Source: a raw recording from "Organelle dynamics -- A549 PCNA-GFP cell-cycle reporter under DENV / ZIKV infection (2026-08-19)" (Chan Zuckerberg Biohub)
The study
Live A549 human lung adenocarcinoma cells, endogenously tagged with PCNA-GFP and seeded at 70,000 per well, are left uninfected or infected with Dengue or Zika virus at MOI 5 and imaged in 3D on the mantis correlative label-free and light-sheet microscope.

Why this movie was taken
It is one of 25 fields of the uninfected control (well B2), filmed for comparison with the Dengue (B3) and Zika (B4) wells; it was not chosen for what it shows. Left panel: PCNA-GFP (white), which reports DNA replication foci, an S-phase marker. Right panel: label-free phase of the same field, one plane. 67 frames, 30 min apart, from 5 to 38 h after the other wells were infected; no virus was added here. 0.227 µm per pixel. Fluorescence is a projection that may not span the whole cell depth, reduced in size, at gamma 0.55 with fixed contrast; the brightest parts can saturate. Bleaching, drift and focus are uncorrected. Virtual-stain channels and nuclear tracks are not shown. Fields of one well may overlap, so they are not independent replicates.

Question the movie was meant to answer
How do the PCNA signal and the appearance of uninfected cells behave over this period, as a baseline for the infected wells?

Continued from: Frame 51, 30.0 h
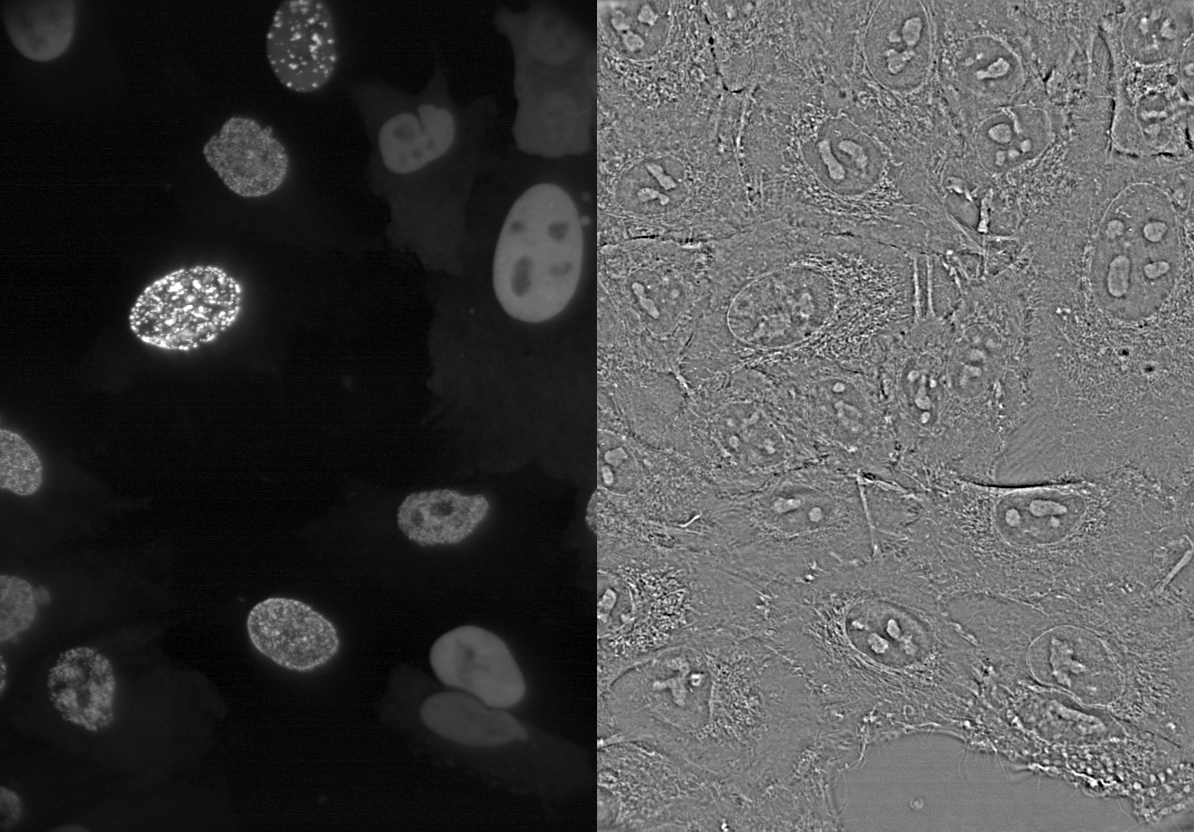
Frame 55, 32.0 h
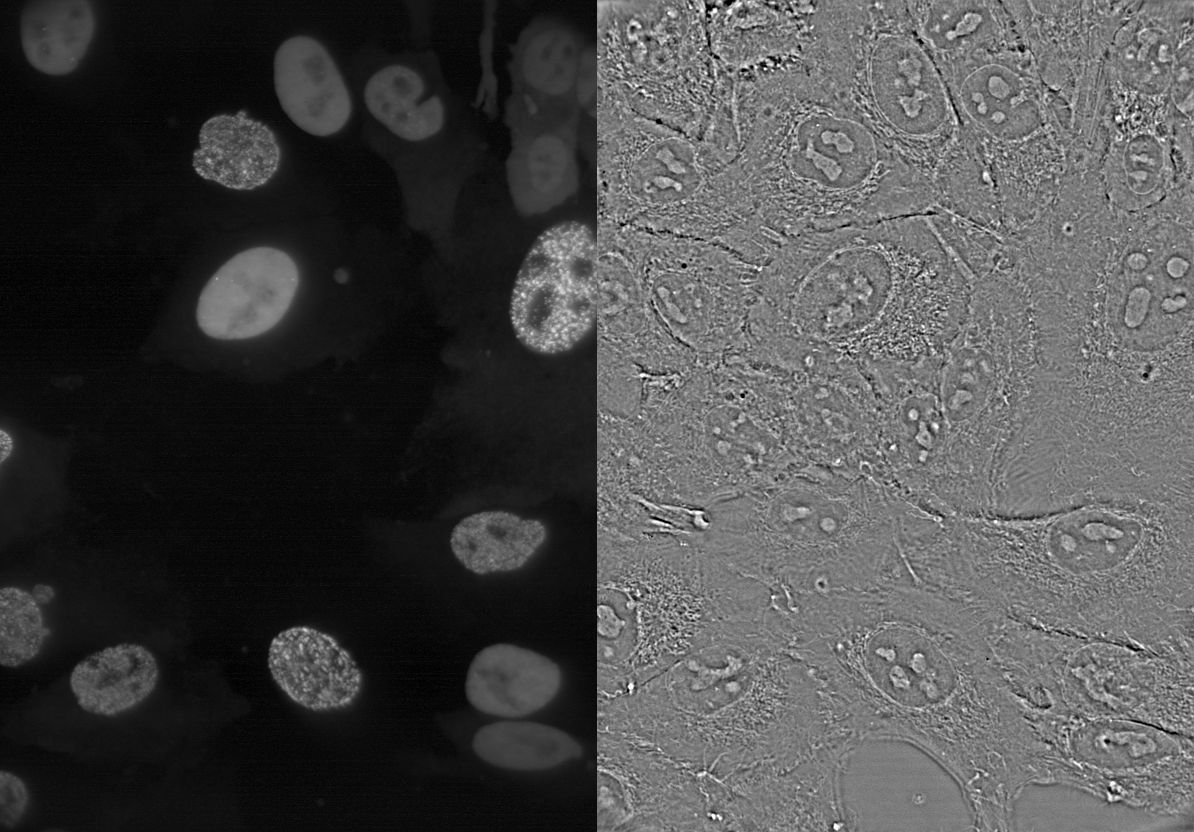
The large oval nucleus finishes S phase. Its coarse, very bright PCNA foci persist at 30.5 h, drop to scattered foci in much brighter nucleoplasm by 31.0 h and are almost gone by 31.5 h. Having entered S around 15 h, it replicated for about 16.5 h, close to the free-edge cell's 15 h. The rapid ending fits clamp release as the last clustered replicons complete. The upper-edge nucleus, already further along, turns smooth by 30.5 h, so both have probably entered G2.

The very large smooth nucleus at the right begins replicating: faint puncta at 31.0 h become dense foci by 31.5 h, with darker nucleoplasm by 32.0 h. Size alone therefore did not mark it as G2; it was probably in G1, perhaps polyploid, though re-replication without division cannot be excluded. The lower-left nucleus shifts from clumps to finer foci, repeating the early-S sequence.

At the free edge, a cell process crosses the open substrate by 30.5 h and broadens, dividing the gap as the sheet spreads.

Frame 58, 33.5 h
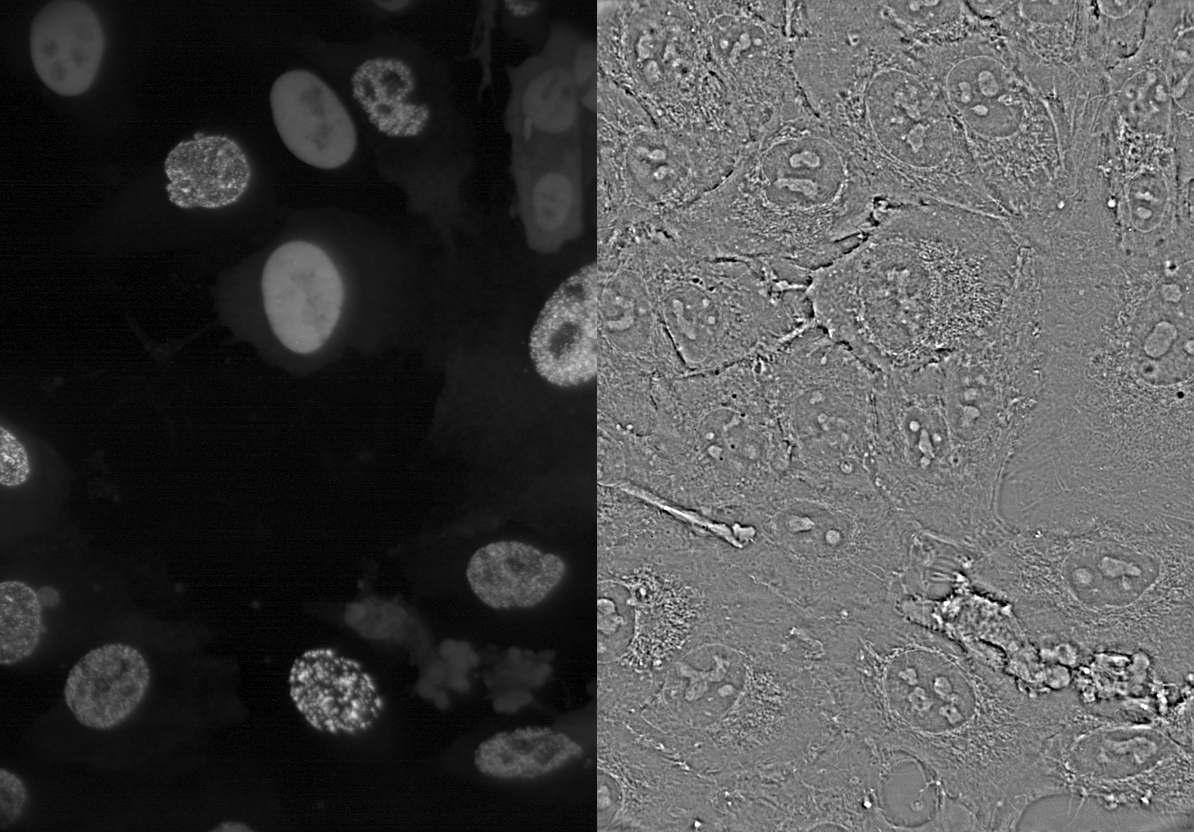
Two G1 cells enter S phase while a third cell breaks down its nuclear envelope. PCNA foci fill the curved nucleus near the top, a daughter of the 25.5 h division with about 7 h of G1, and the lower nucleus of the right-hand pair by 32.5 h. The latter is a daughter of the 22.5–23.0 h division; its sister, the lower-left nucleus, began at 29.5 h, so these sisters are about 3 h out of step. In the curved nucleus the foci strengthen into clumps and the nucleoplasm darkens, fitting clamp loading from the free pool.

The upper member of that pair is the free-edge cell whose foci vanished at 27.0 h. It loses its nuclear PCNA boundary by 32.5 h as the cell contracts, so its G2 lasted about 5.5 h. It blebs by 33.0 h and becomes several dim, lumpy bodies by 33.5 h. It could be dividing into blebbing daughters or dying by fragmentation; no clear PCNA-positive nuclei have re-formed to decide this.

The central nucleus, about 12.5 h into S and now low in the field, gathers fine foci into fewer, very bright ones, suggesting passage into late S. The large oval nucleus stays smooth, supporting G2, while its cell's left margin retracts and gaps open beside it, probably from contractile tension. Below, spreading cells narrow the cell-free hole.

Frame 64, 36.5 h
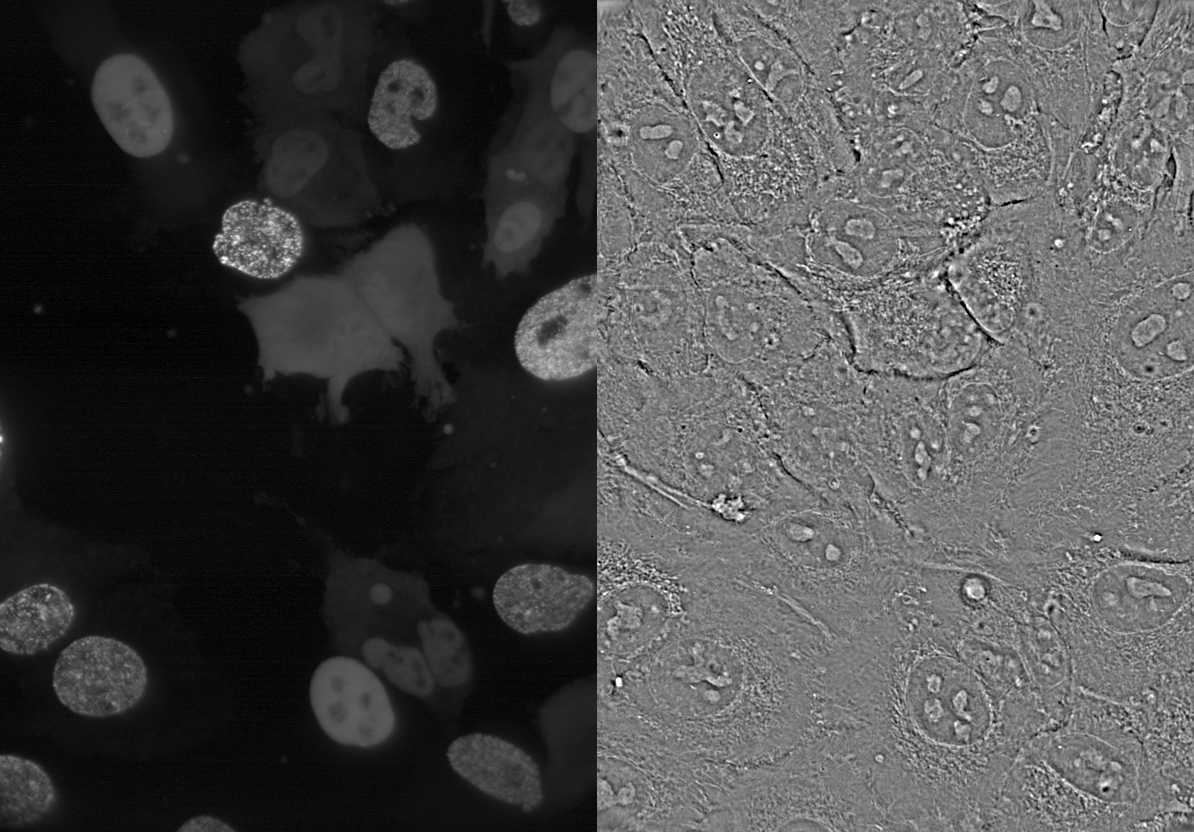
The G2 cell that had replicated for about 16.5 h divides. PCNA is nuclear at 34.0 h but fills the still-angular cell by 34.5 h, about 3 h after its foci nearly vanished. At 35.0 h it is a sphere crossed by a chromosome plate, and by 35.5 h it is two blebbing daughters. They respread by 36.5 h, yet nuclear PCNA barely exceeds cytoplasmic, where the daughters of 11.0 and 12.5 h had reached three-fold or more within the hour; nuclear import is perhaps delayed. The smooth nucleus above it opens its envelope by 34.0 h, 3.5 h after its own foci vanished, and yields spreading daughters with PCNA-positive nuclei, one misshapen.

The lumpy bodies of 33.5 h were a division, not death. By 34.0 h they have drawn together into one spread cytoplasm, and by 34.5 h it holds two PCNA-positive nuclei side by side without a clear boundary, so failed cytokinesis is likely; a small round PCNA-positive body, refractile in phase, remains unexplained.

The central nucleus, now low in the field, confirms late S: its bright foci collapse to a few spots by 34.5 h and are almost gone by 35.0 h, about 14 h after S entry. The budded nucleus near the dividing pair, 13 h into S, gains brighter rim foci, suggesting mid-S.

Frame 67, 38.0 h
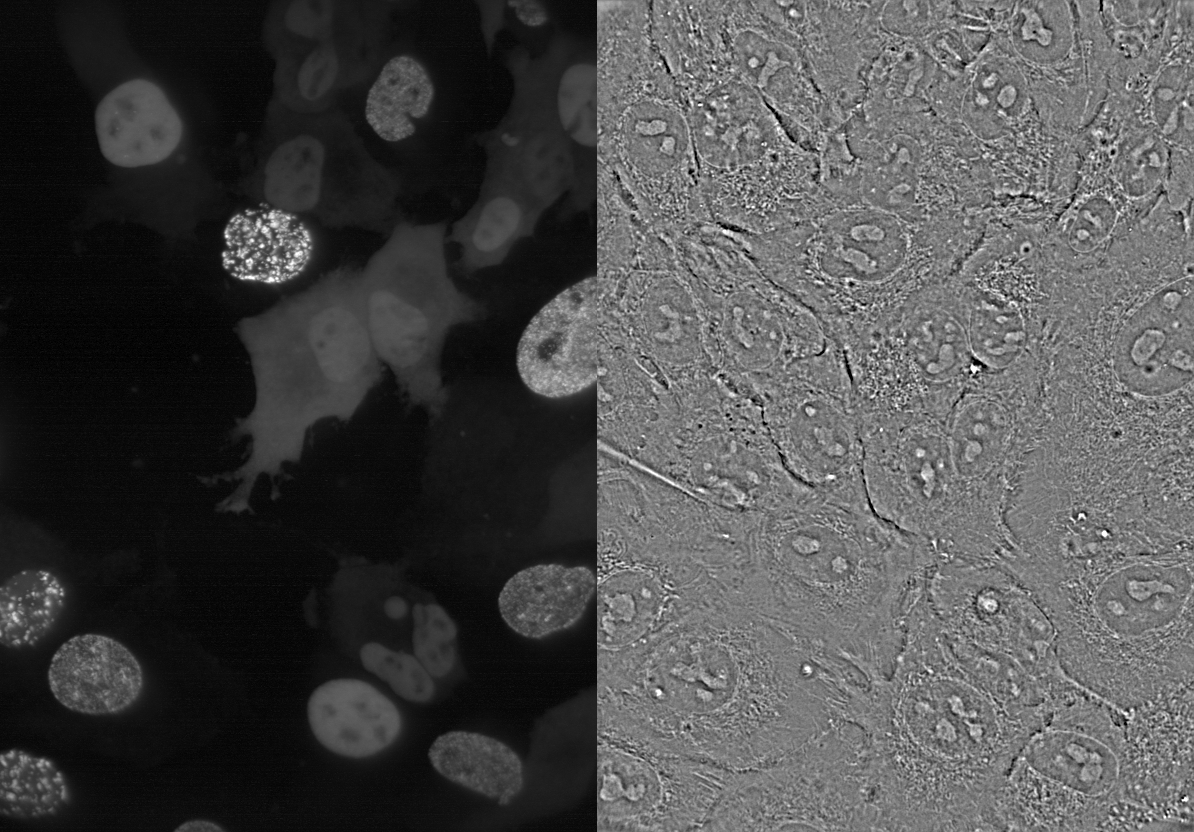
The newest daughters finally rebuild import-competent nuclei. PCNA outlines faint nuclei by 37.0 h and fills them, with nucleolar voids, by 37.5–38.0 h. That is about 2 h after division, so nuclear import was slow but not blocked, and a large cytoplasmic pool remains. One daughter sends out a long, branched protrusion among neighbours without visible PCNA, probably by actin-driven spreading.

The budded nucleus, now 15 h into S phase, passes from mid to late S: its fine foci become larger, separate and very bright on darkening nucleoplasm by 38.0 h. Two nuclei at the left edge coarsen similarly. The very large nucleus, about 7 h into S, keeps mostly fine foci. The central cell still has smooth PCNA 3 h after its foci vanished, consistent with G2. The upper-left nucleus whose foci vanished at 26.5 h has also stayed smooth, for 11.5 h without dividing, so it is probably held in an unusually long G2.

The side-by-side nuclei remain together without a clear boundary, strengthening but not proving failed cytokinesis.

Uninfected cells therefore still replicate their DNA and rebuild nuclei after mitosis at 38 h, with unequal timing, occasional misshapen nuclei and many PCNA-negative neighbours as the baseline.

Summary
PCNA clamps assemble on DNA during replication and are released afterwards, so these uninfected A549 cells reveal their cell-cycle position. The cells cycled asynchronously throughout 5–38 h. Smooth G1 nuclei filled with foci within 30–60 minutes (9.0, 15.0, 21.0 h). Early clumps became finer and more even; later, foci often gathered at the nuclear rim, then became few, large and very bright. These collapsed quickly, probably as the last clustered replicons finished and clamps were unloaded. Four cells followed from start to end replicated for about 14, 14, 15 and 16.5 h. G1, timed from birth, ranged from 6.5 to 17 h; one sister pair entered S phase together after about 7.5 h, another about 3 h apart. G2 lasted about 2–5.5 h, but one nucleus stayed smooth for 11.5 h after S phase without dividing. PCNA then filled the cell as the envelope opened, and daughters typically separated within about an hour, blebbed, re-imported PCNA and respread, often tethered by lasting bridges. Spreading and division closed the open substrate in view by 38 h.

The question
The movie answers this partly. It clearly shows baseline PCNA behaviour: fine foci (5.0, 13.0 h), early-S clumps (21.0 h), late-S foci (30.0, 38.0 h), smooth G1 or G2 nuclei, and cell-wide PCNA in mitosis (5.0, 16.5, 34.5 h). Phase shows flattened cells with dense nucleoli and granules, transient rounding and blebbing, and a sheet that becomes confluent. I confirmed no death; the two suspected cases (19.0, 33.5 h) proved to be divisions, the second probably with failed cytokinesis. Misshapen nuclei, possible micronuclei and granule-rich cells occur without virus. One field, with cells entering and leaving and many lacking visible PCNA, cannot give population rates or show any viral effect.

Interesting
1. S phase is long: 14–16.5 h in four cells here and 13–17.5 h in ten cells from two other fields of this well, against about 7 h in HeLa cells [PMC3447815]. One cell born at 5.5 h had 15 h of G1 and 14 h of S and had not divided by 38 h, a cycle of over 32 h. Replication could be slowed by imaging light, the tag or crowding, or this may be normal here. The duration is fairly certain, the cause unknown. Test with lower light doses and EdU pulses in untagged, unimaged cells.

2. Clumped PCNA precedes finer foci in all nine nuclei tracked from S entry, often with darker nucleoplasm, whereas early S in HeLa cells is described as small, diffuse foci [PMC3447815]. Origins may fire first in clustered domains, temporarily depleting free clamps. The pattern is repeatable; the mechanism is a guess. Test with sequential EdU/BrdU labelling, super-resolution imaging and FRAP of free PCNA.

3. The lumpy bodies of the 33.5 h division draw together into one cytoplasm with two side-by-side nuclei, and a very large nucleus starts replicating at 31.0–31.5 h. Failed cytokinesis could create polyploid cells that keep cycling. Confidence is moderate for the failed division and low for the link, since the two cells do not share a lineage in view. Test with a membrane marker, DNA-content measurement and longer tracking.

